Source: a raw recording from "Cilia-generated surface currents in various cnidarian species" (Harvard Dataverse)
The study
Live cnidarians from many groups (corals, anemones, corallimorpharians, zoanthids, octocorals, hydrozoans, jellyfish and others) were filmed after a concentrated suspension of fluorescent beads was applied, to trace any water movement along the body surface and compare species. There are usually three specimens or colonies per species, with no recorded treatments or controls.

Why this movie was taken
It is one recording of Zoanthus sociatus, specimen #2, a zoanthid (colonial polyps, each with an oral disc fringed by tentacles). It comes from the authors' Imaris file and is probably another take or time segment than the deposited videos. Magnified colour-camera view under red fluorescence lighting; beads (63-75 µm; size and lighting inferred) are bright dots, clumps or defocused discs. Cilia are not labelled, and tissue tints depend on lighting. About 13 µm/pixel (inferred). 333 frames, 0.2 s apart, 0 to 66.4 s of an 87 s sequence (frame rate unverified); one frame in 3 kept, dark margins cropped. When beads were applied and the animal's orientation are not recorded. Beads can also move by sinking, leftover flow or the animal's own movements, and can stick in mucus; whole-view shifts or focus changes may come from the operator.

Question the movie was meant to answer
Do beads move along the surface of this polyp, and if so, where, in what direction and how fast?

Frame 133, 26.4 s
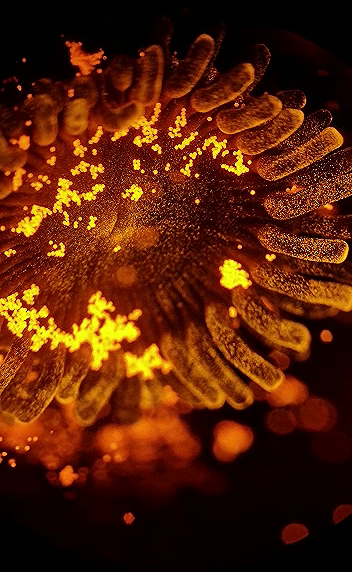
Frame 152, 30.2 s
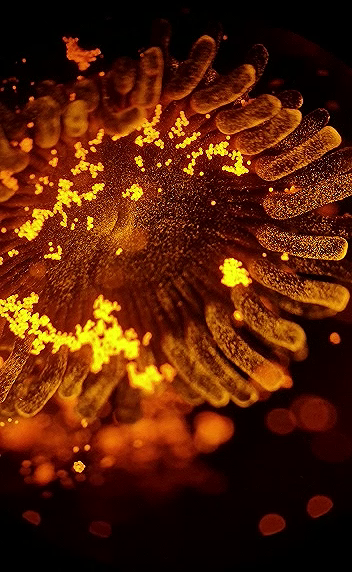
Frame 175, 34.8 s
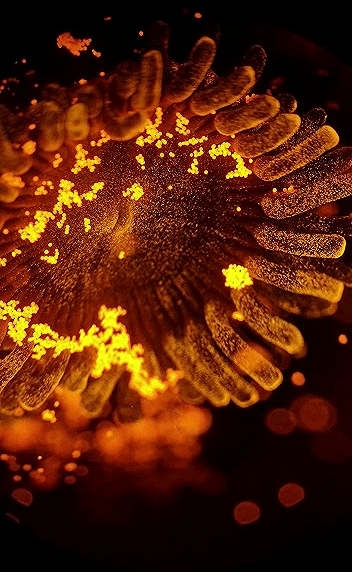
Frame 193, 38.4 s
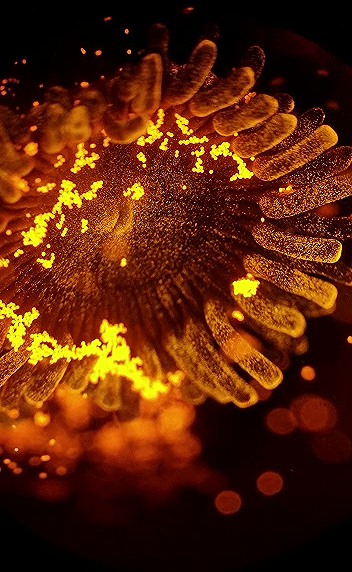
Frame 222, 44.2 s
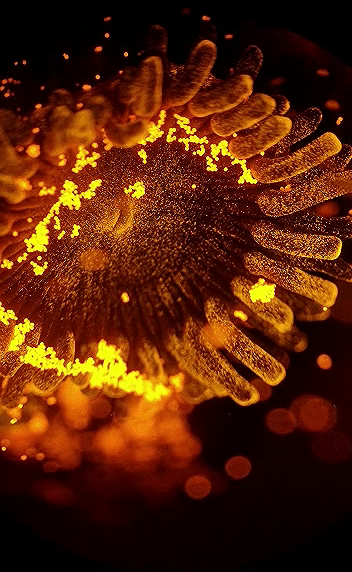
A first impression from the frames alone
Bead speed may scale with distance from the mouth, as in a stagnation-point flow, rather than showing stronger marginal cilia. Seen: the pair barely moves beside the mouth for about 10 s, then its distance from the start grows ever faster until about 44 s, after which speed looks nearly steady to the gap. Other single beads also speed up toward the rim. Inference: the notes credit stronger marginal cilia or mucus holding the inner beads. A third option is water descending at the mouth and spreading over the disc, where speed rises roughly with radius near the centre and then levels off. A uniformly ciliated disc with central inflow could then give the acceleration without regional differences in cilia.

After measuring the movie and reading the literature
Beads speed up leaving a zoanthid's mouth
In one Zoanthus polyp all 10 loose beads that could be tested sped up as they moved away from the mouth, and in the polyp first seen 5 of 7 moving beads did so (all on the lower side or lower right, plus one on the right edge), while beads on its left hardly moved; why the beads start slowly (spreading water, weaker cilia or sticky mucus at the mouth) was not tested.

A pair of beads creeps beside the mouth of this Zoanthus polyp, then runs to a tentacle gap. Tracking confirms it: about 1 px/s at 20-25 px from the mouth, 3.7 at 36, 8.9 at 61, then 8-9.4 to 123 px, slowing at the tentacles. The doublet was there by about frame 36, and tissue moved at most 4 px.

The tests that would decide the cause could not be run: cilia, mucus and vertical flow are not visible. One test that could be run went against the simple idea. Taken over every direction in this movie, speed hardly depends on distance from the mouth (correlation 0.13 with time removed, 16 tracks), and only 8 of 13 testable tracks, or 5 of 7 moving ones, speed up. Left and upper beads mostly creep below 1.5 px/s. The pattern is firm only for 3 of 3 well-followed groups in the lower and lower-right sectors, which reach 8-10 px/s near r 54-64 at about 16, 21 and 42 s.

Specimen 3 is the better case. All 10 of 10 testable tracks speed up outward (8 of 9 in an earlier cut), and this survives moving the mouth point by 8 px and keeping beads that barely moved. Speed follows radius (0.66 with time removed; interval 0.51-0.80). Time has no clear effect (-0.08), though the interval, -0.45 to 0.31, allows a moderate one. Few tracks lie outside the lower/right side. The other take of specimen 2 is mixed and specimen 1 cannot be tested.

So delayed release cannot be the only cause in specimen 3, but sticking matters elsewhere: a clump stays put, one bead sits and then jumps, and the late pair is faster than earlier beads at the same inner radius. A step fits the pooled main tracks best, a ramp fits the pair.

Defocused beads overlying the disc often move inward, as recirculation would require, but almost all travel leftward in the image, some pass the mouth, and sharpening may be refocusing. Drift remains possible.

Could processing cause it? Dropping frames and cropping cannot create a several-fold speed change along one track, but projection of a tilted, dished disc could shape part of it, and wrong scale or frame rate would change only the units.

I favour a diverging outward current with a slow centre, at about even odds. Uniform cilia are untested. PMC13111671 already reports Zoanthus flow away from the mouth and tracks differing in speed; what is left is the radial profile, clear in one specimen and partial in another.

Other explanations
1) Fewer, weaker or less aligned cilia near the mouth: about 40% as a contributor, untested (no cilia visible). FOR: the extra slowness inside r 30 and the gradual ramp fit equally; the flecked central disc seems to give way to furrows near r 55-60 on the lower side (my reading of checks, no clean boundary), and the pooled step fit falls at r 60. 2) Mucus or adhesion with delayed release: about 40% as a contributor. FOR: static clump above the mouth, creeping left beads, the sit-then-jump bead, the late pair faster than earlier beads at r 30-38, larger objects slower in specimen 3 (partial -0.28). AGAINST it as sole cause: the doublet turns while creeping; specimen 3 shows no clear time effect. 3) Tilt, raised lip and projection: about 25% for a substantial share, especially the left/upper slowness; lower-side texture does not show it. 4) Gravity on dense beads down a tilted disc: about 20%; orientation unknown, fast sectors are mainly image-lower/right. 5) Muscle stretch of the disc: under 3%.

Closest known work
Nearest, opened: PMC13111671, same species and dataset, outward flow from the mouth and variation in track speed; left as new is only the speed-versus-radius profile and its position-not-time test, in one specimen clearly. PMC13319206, opened in passages: black corals, ciliary flow goes towards the mouth and then laterally to the tentacles, and ciliary density did not differ between tentacle, mouth edge and coenosarc; different order, no radial profile in those passages. Abstracts only, not opened: PMC7200650 (ciliary vortices in Porites); PMC3262695 (stagnation-point theory, speed linear in distance, no animal).

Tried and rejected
Whole-frame registration was driven by beads; tissue patches used instead. The first tracker in the other movies was noisy and probably caught pigment flecks; replaced by a strict bead mask. Tracking the early triplet failed. Frames before about 33 left out for view shifts. A radial law for all directions was rejected in the main movie. Texture in specimen 3 was too smooth to settle foreshortening. Specimen 1 inward-then-outward tracks are mostly straight passes, not counted as proof of a stagnation point. My first statement that time adds nothing was narrowed after the bootstrap.

